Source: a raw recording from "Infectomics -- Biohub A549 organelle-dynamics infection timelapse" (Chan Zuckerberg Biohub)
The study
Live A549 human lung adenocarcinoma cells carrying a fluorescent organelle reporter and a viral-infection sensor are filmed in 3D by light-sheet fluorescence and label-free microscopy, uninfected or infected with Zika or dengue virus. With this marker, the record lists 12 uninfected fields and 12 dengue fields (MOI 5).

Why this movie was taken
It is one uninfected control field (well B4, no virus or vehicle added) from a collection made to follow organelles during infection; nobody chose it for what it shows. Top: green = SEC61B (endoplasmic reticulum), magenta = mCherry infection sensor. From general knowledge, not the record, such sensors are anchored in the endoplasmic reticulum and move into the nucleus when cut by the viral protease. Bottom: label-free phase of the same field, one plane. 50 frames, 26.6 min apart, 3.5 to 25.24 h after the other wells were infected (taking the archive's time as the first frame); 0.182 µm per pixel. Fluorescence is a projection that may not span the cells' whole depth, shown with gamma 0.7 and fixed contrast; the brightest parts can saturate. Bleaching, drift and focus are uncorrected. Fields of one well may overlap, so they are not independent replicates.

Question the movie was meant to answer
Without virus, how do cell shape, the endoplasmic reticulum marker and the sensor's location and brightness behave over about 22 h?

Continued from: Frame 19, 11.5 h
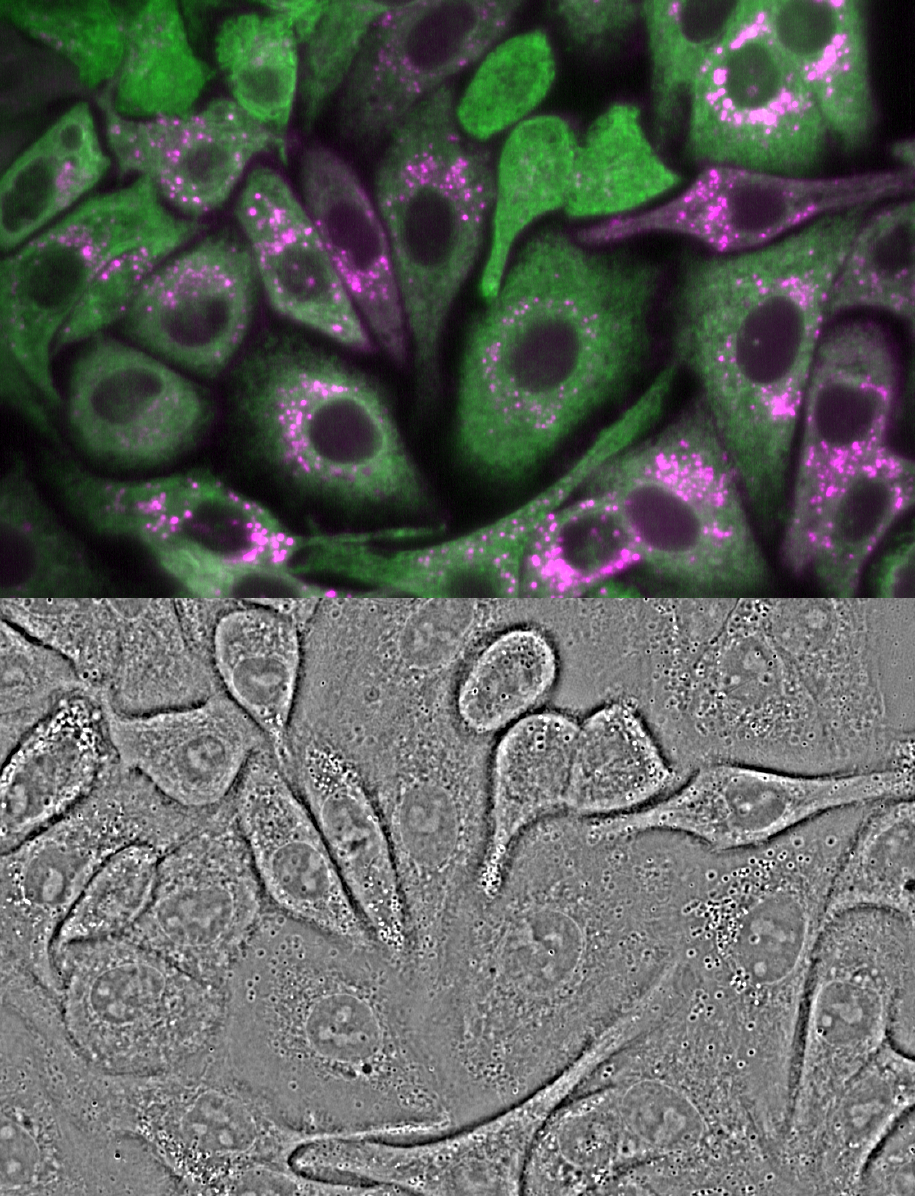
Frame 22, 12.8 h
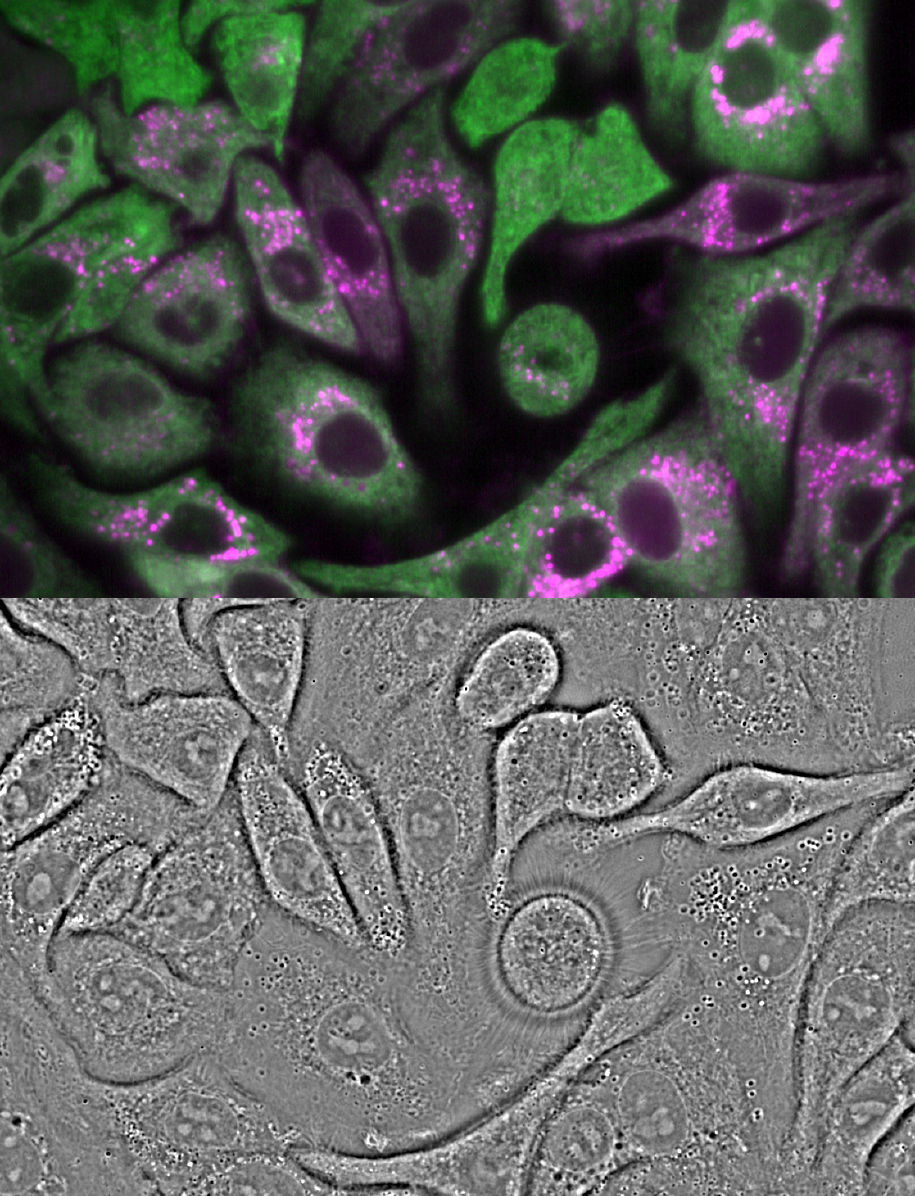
The large central cell abruptly rounds up, most likely entering mitosis, which would be the second division among these uninfected cells. It is still spread with an intact nucleus at 12.4 h, but by 12.8 h it is a smooth ball about 18 µm wide, ringed in phase by radial lines that may be retraction fibres. Actomyosin tension and adhesion loss probably drive this. The absence of blebs argues against apoptosis, though division would confirm mitosis. Its large SEC61B-poor nucleus gives way to a small dark centre within curved ER, suggesting nuclear envelope breakdown, but chromosomes are unmarked.

Rounding gathers its few mCherry puncta around that centre, mostly to one side, and does not raise its SEC61B signal. Thickness alone may therefore not explain the SEC61B-bright neighbours.

The upper spindle cell near the lower edge withdraws its thin tail by 11.9 h, while the lower daughter continues spreading. The large hazy nucleus near the lower edge stays about 45% above its starting mCherry level without climbing further; other interphase nuclei gain little.

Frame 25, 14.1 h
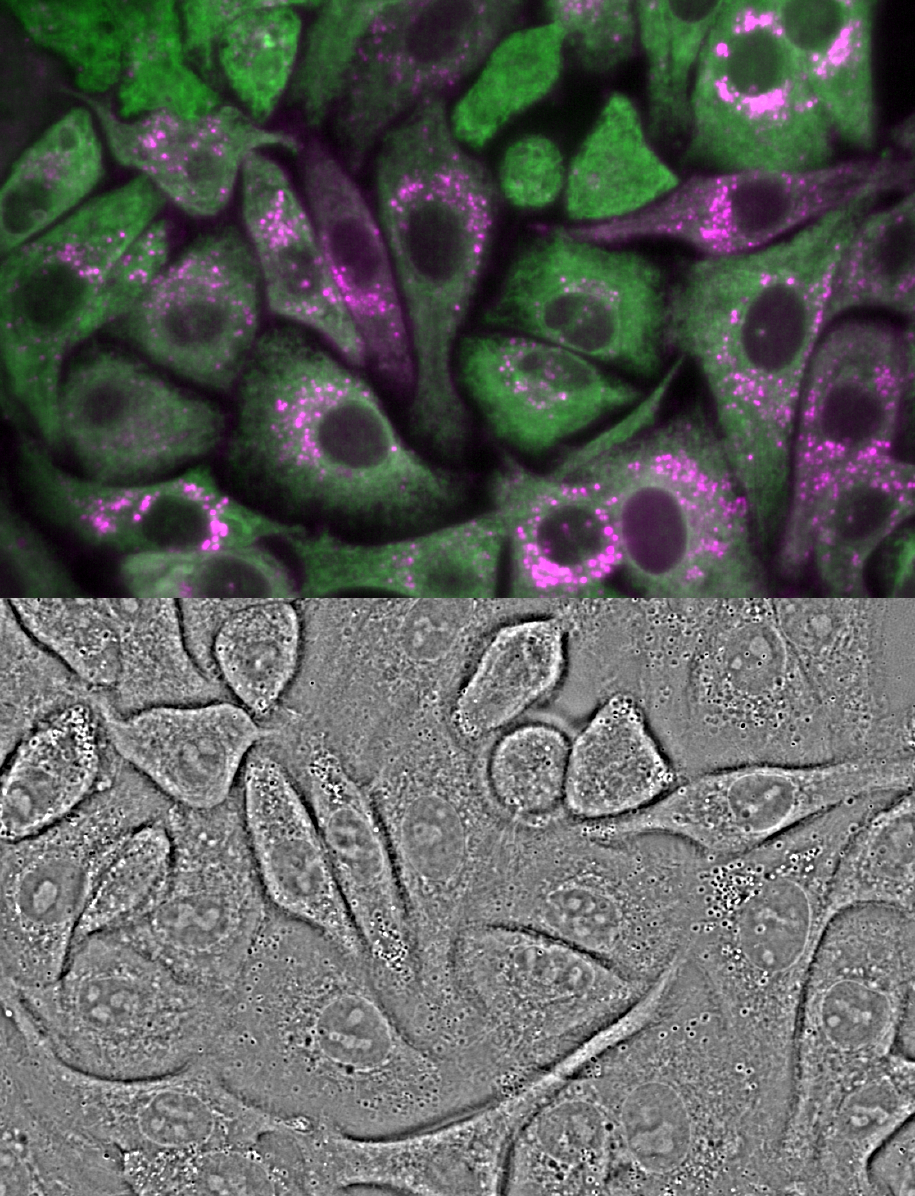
The central cell completes mitosis, confirming the second division in this uninfected field. By 13.3 h it has become two rounded daughters. SEC61B-marked ER outlines a narrow, curved dark bar in each, probably condensed chromosomes in telophase. By 13.7 h the bars have given way to broad, oval SEC61B-poor nuclei, as expected when the envelope reseals and chromatin decondenses. By 14.1 h both daughters have flattened, spread ER into their margins and regained nucleoli in phase. Both inherit mCherry puncta, more evenly than the first pair, so strongly unequal sharing is not a rule. Their nuclei gain no clear diffuse mCherry, so envelope breakdown again leaves no obvious false-positive signal.

The SEC61B-bright pair separates: between 13.7 and 14.1 h the left cell withdraws its long tail and becomes a ball, while its partner becomes triangular. This confirms two cells. Mitotic entry, detachment or early death could explain the rounding; another SEC61B-bright cell near the upper edge rounded at 13.7 h and partly re-spread without dividing.

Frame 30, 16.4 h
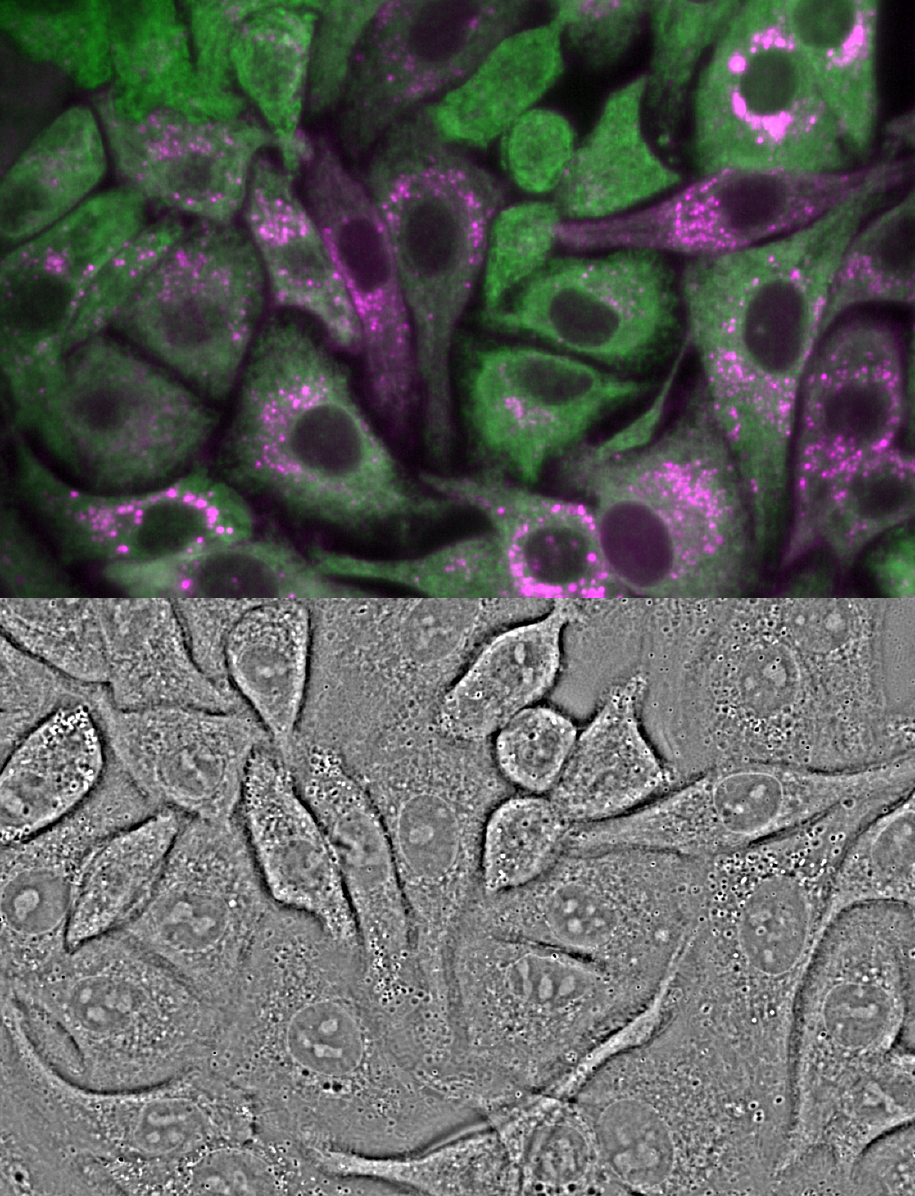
The SEC61B-bright cell that rounded at 14.1 h was dividing, the third division seen in this uninfected field, so detachment and early death are ruled out as the cause. By 14.6 h two small balls replace it. The daughter beside the central cells starts spreading by 15.0 h and becomes a teardrop pointing into the space next to them; its sister stays compact through 16.4 h, perhaps because its bright neighbours hem it in. Both keep strong SEC61B signal and few puncta, which suggests inherited expression as well as thickness.

In the central daughters, the upper nucleus changes from a lobed to a smooth oval outline between 14.6 and 15.9 h, probably nuclear reshaping after mitosis, and puncta cluster beside both nuclei.

The large nucleus near the lower edge stays faintly mCherry-hazy throughout, without a sustained rise. Cytoplasm above or below it, or a little free mCherry, could explain this; without virus, faint nuclear signal alone cannot indicate infection.

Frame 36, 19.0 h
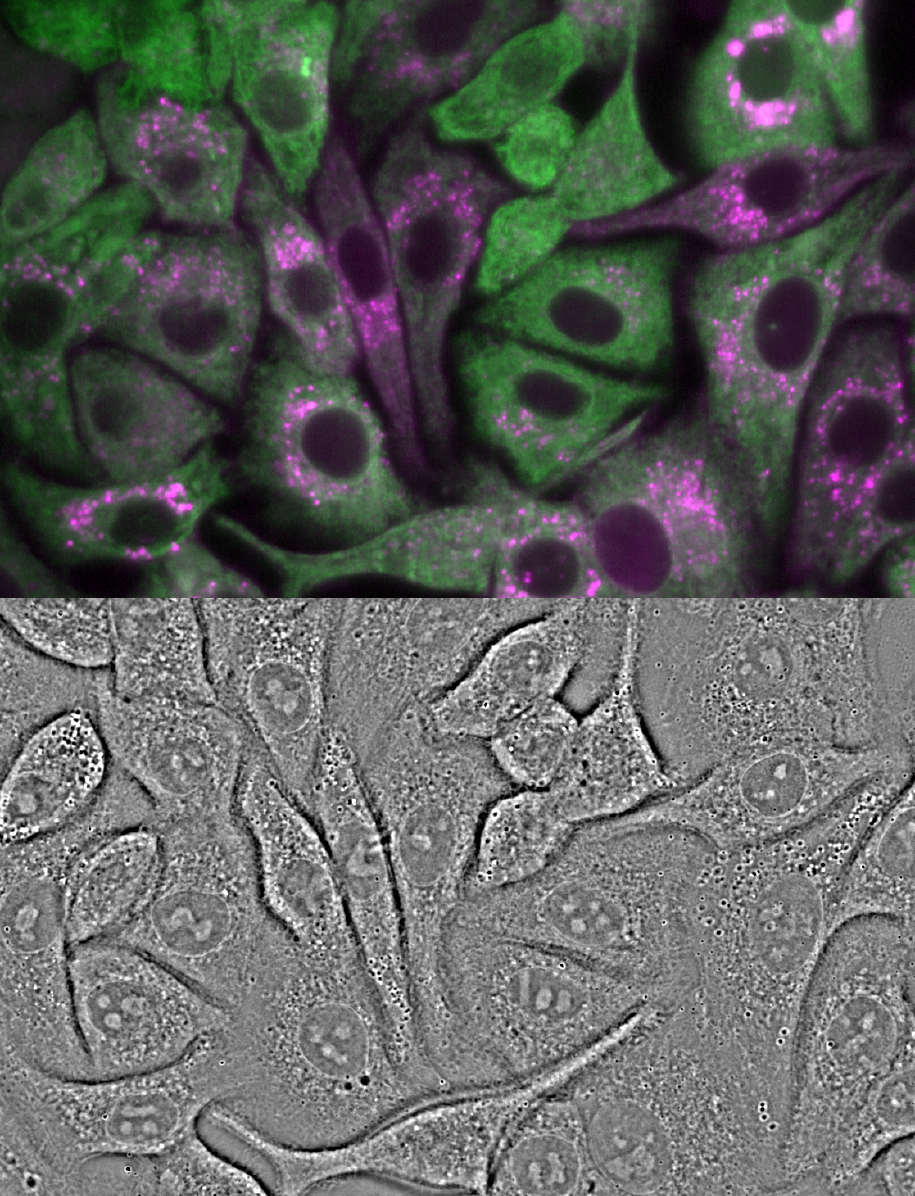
The uninfected cells are in a phase of shape change without any new division, mostly migrating and elongating within a more crowded layer. The bipolar cell along the lower edge shortens its right arm by roughly 15 µm, and its body widens. By 18.6 h its left end forks around a newly opened gap, leaving a concave edge stretched between two attachments. SEC61B fills the widening body, so this looks like actomyosin tension and retraction with adhesion holding the left end. The large flat cell above pulls in its lower-right extension.

The SEC61B-poor, sensor-rich spindle cell beside it lengthens downward between its neighbours while its nucleus moves only about 2 µm, so this is extension more than whole-cell travel. Its puncta stay packed between the nucleus and the growing tip, whereas an earlier migrating cell carried them behind, so puncta position does not reliably mark the rear.

The late-spreading sister from the third division loses its rounded phase edge by 19.0 h but stays small. The teardrop cell near the upper edge flattens, exposing its nucleus. Several nuclei sharpen together, favouring a change in sampled depth or flattening; none shows a sustained mCherry gain.

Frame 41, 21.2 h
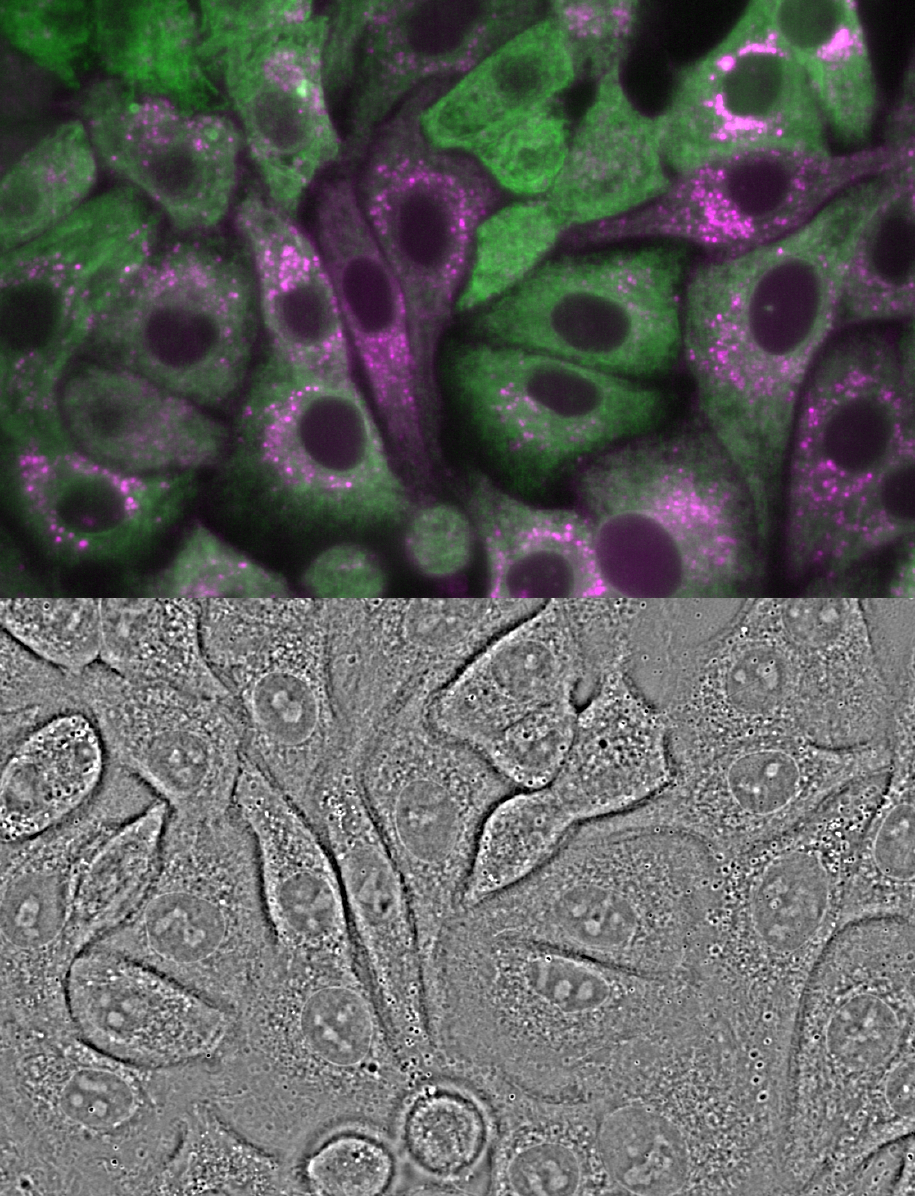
The arm-bearing cell along the lower edge very probably divides, the fourth division seen in this uninfected field. It pulls in its left end by 19.9 h, shortens its right arm by 20.4 h, forms one phase-bright ball by 20.8 h, and is replaced by two separate balls at 21.2 h. Its earlier arm shortening may therefore have been partly preparation for mitosis rather than only migration. The daughters keep patchy SEC61B signal with few visible puncta and no clear dark nucleus yet, so sensor location cannot be judged there.

The lower of the two earlier spindle cells, which had crawled past its partner to the lower border, withdraws by 19.5 h and leaves fine radial fibres in phase. A rounded cell stands in its place at 19.9 h and re-spreads by 20.4 h. This is probably mitotic rounding, perhaps a further division, but most of it lies outside the field.

The punctum-rich cell to the left flattens as these neighbours withdraw: its phase edge softens, its nucleus broadens, and its packed puncta spread around it, again changing local mCherry by redistribution.

Near the upper edge, the triangular SEC61B-bright cell loses its long process, and the late-spreading sister flattens against its neighbour. Interphase nuclei show no sustained mCherry gain.

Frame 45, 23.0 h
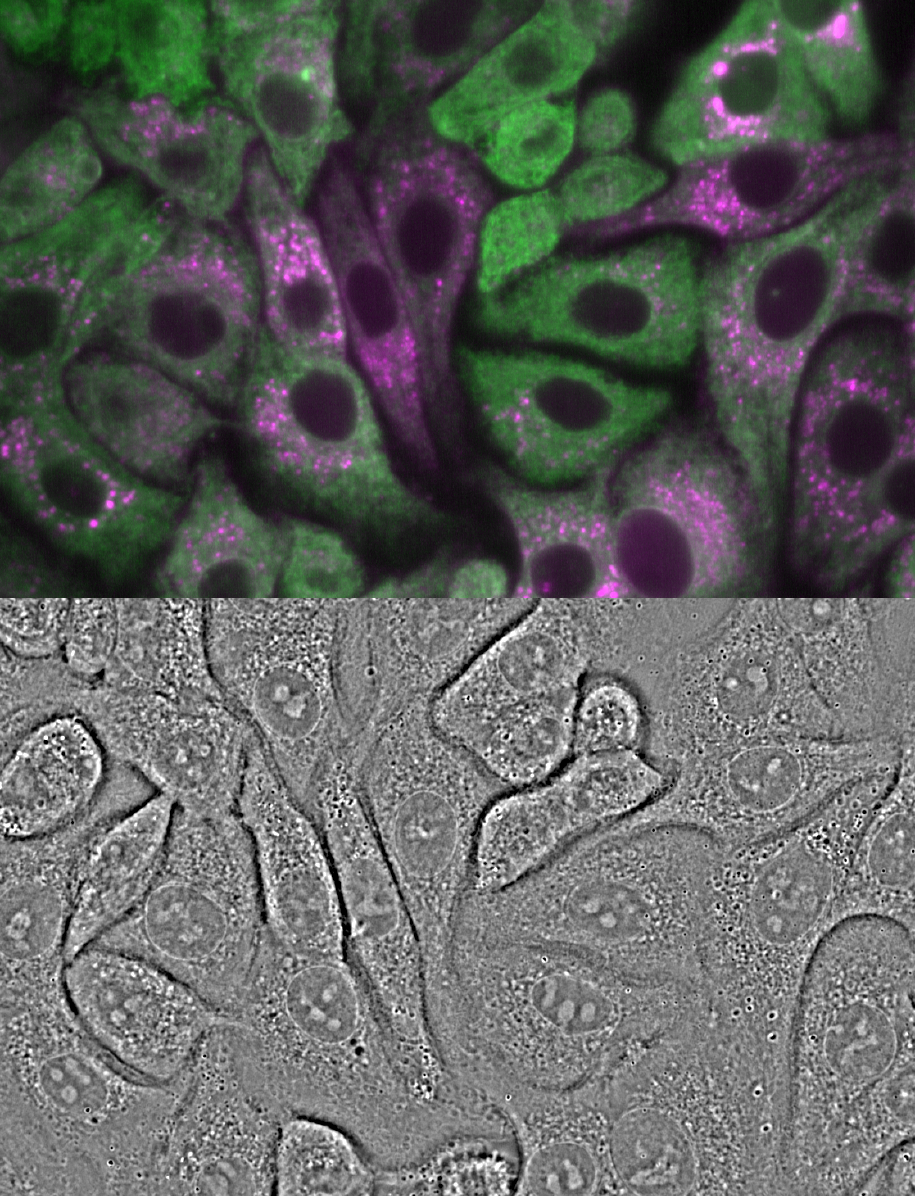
The triangular SEC61B-bright cell near the upper edge divides, the fifth division seen in this uninfected field. It becomes a smooth ball by 21.7 h and two balls by 22.1 h, so losing its long process at 21.2 h was probably preparation for mitosis. Spreading is again unequal: the lower daughter elongates against the teardrop cell from 22.6 h, while the upper stays compact at 23.0 h, perhaps confined by neighbours, as suggested for the third division. Both keep SEC61B signal with few puncta.

In the upper-left corner a SEC61B-bright cell very probably makes the sixth division, partly outside the field. It draws in its pointed margin and rounds by 22.1 h. By 22.6 h two bodies occupy its place, the inner one with a blebbed edge as is common at cytokinesis, and by 23.0 h both show SEC61B-poor centres, probably re-forming nuclei.

The two balls at the lower edge remain linked by a thin strand in phase, possibly an intercellular bridge, which strengthens the case for the fourth division. The left one flattens into an angular cell by 23.0 h, while the other stays rounded and partly leaves the field.

Interphase nuclei gain no sustained mCherry, and the large hazy nucleus is unchanged.

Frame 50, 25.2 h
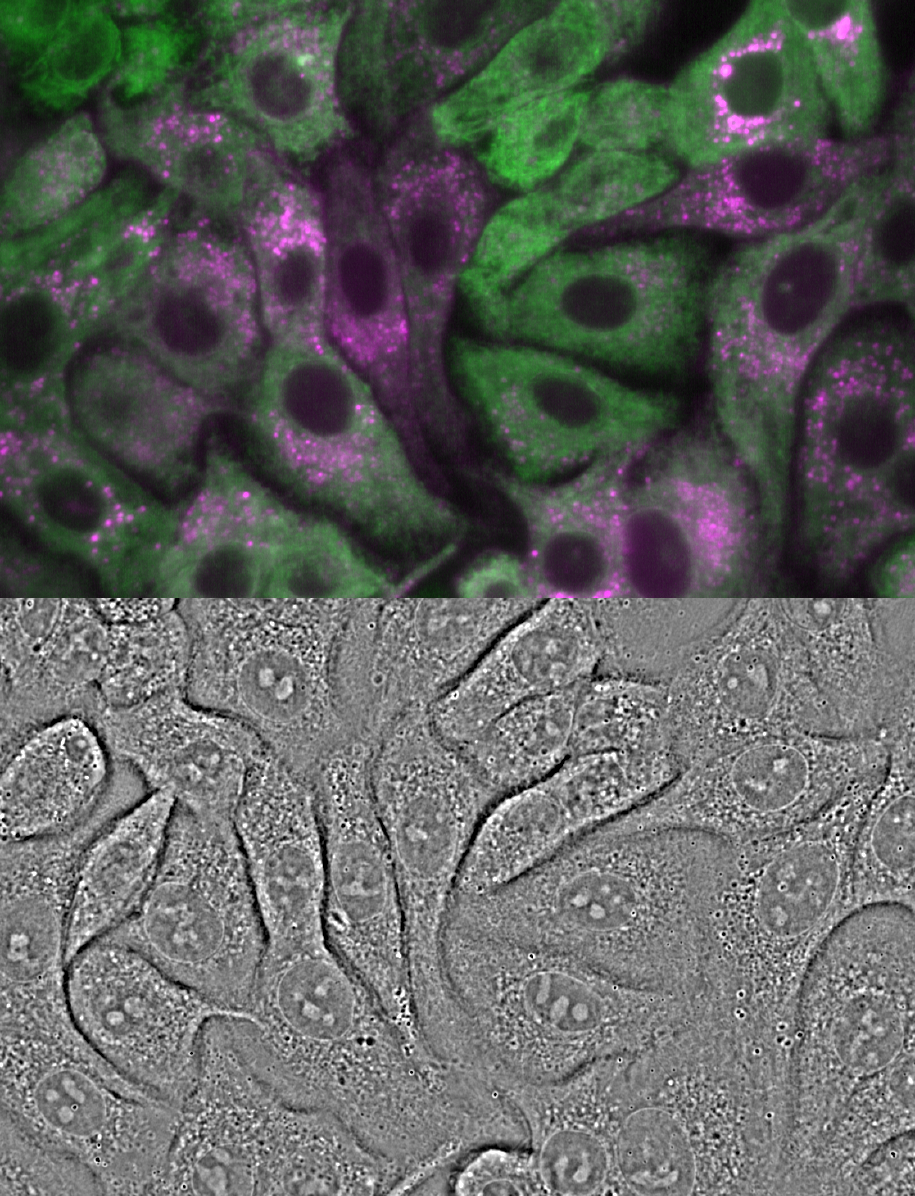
The cells end the movie by dividing and re-spreading, which tightens the uninfected layer. Near the upper-left edge, the SEC61B-bright neighbour of the corner daughters makes the seventh division seen. It is flat with one nucleus at 23.5 h, a ball with a small dark SEC61B-poor bar at 23.9 h, and two separate balls at 24.4 h, one partly beyond the field edge; the inner one is flatter by 25.2 h. Cells in this SEC61B-bright group thus divided within about 2 h of each other.

The compact daughter of the fifth division flattens gradually from 23.5 h into a polygon wedged between SEC61B-bright neighbours, so its delay was temporary. The teardrop cell meanwhile pushes an ER-filled tip down along the upper central daughter.

At the lower edge, the left daughter spreads broadly while the right stays rounded. A straight strand beside them carries SEC61B and mCherry by 24.8 h, perhaps the stretched intercellular bridge, although a new thin protrusion is possible.

Nuclear contrast dips at 24.4 and 25.2 h with the surrounding ER, favouring sampled depth. The large hazy nucleus ends close to its starting mCherry level and looks more sensor-rich mainly because SEC61B over it has faded. No established interphase nucleus fills with mCherry as expected from protease cleavage.

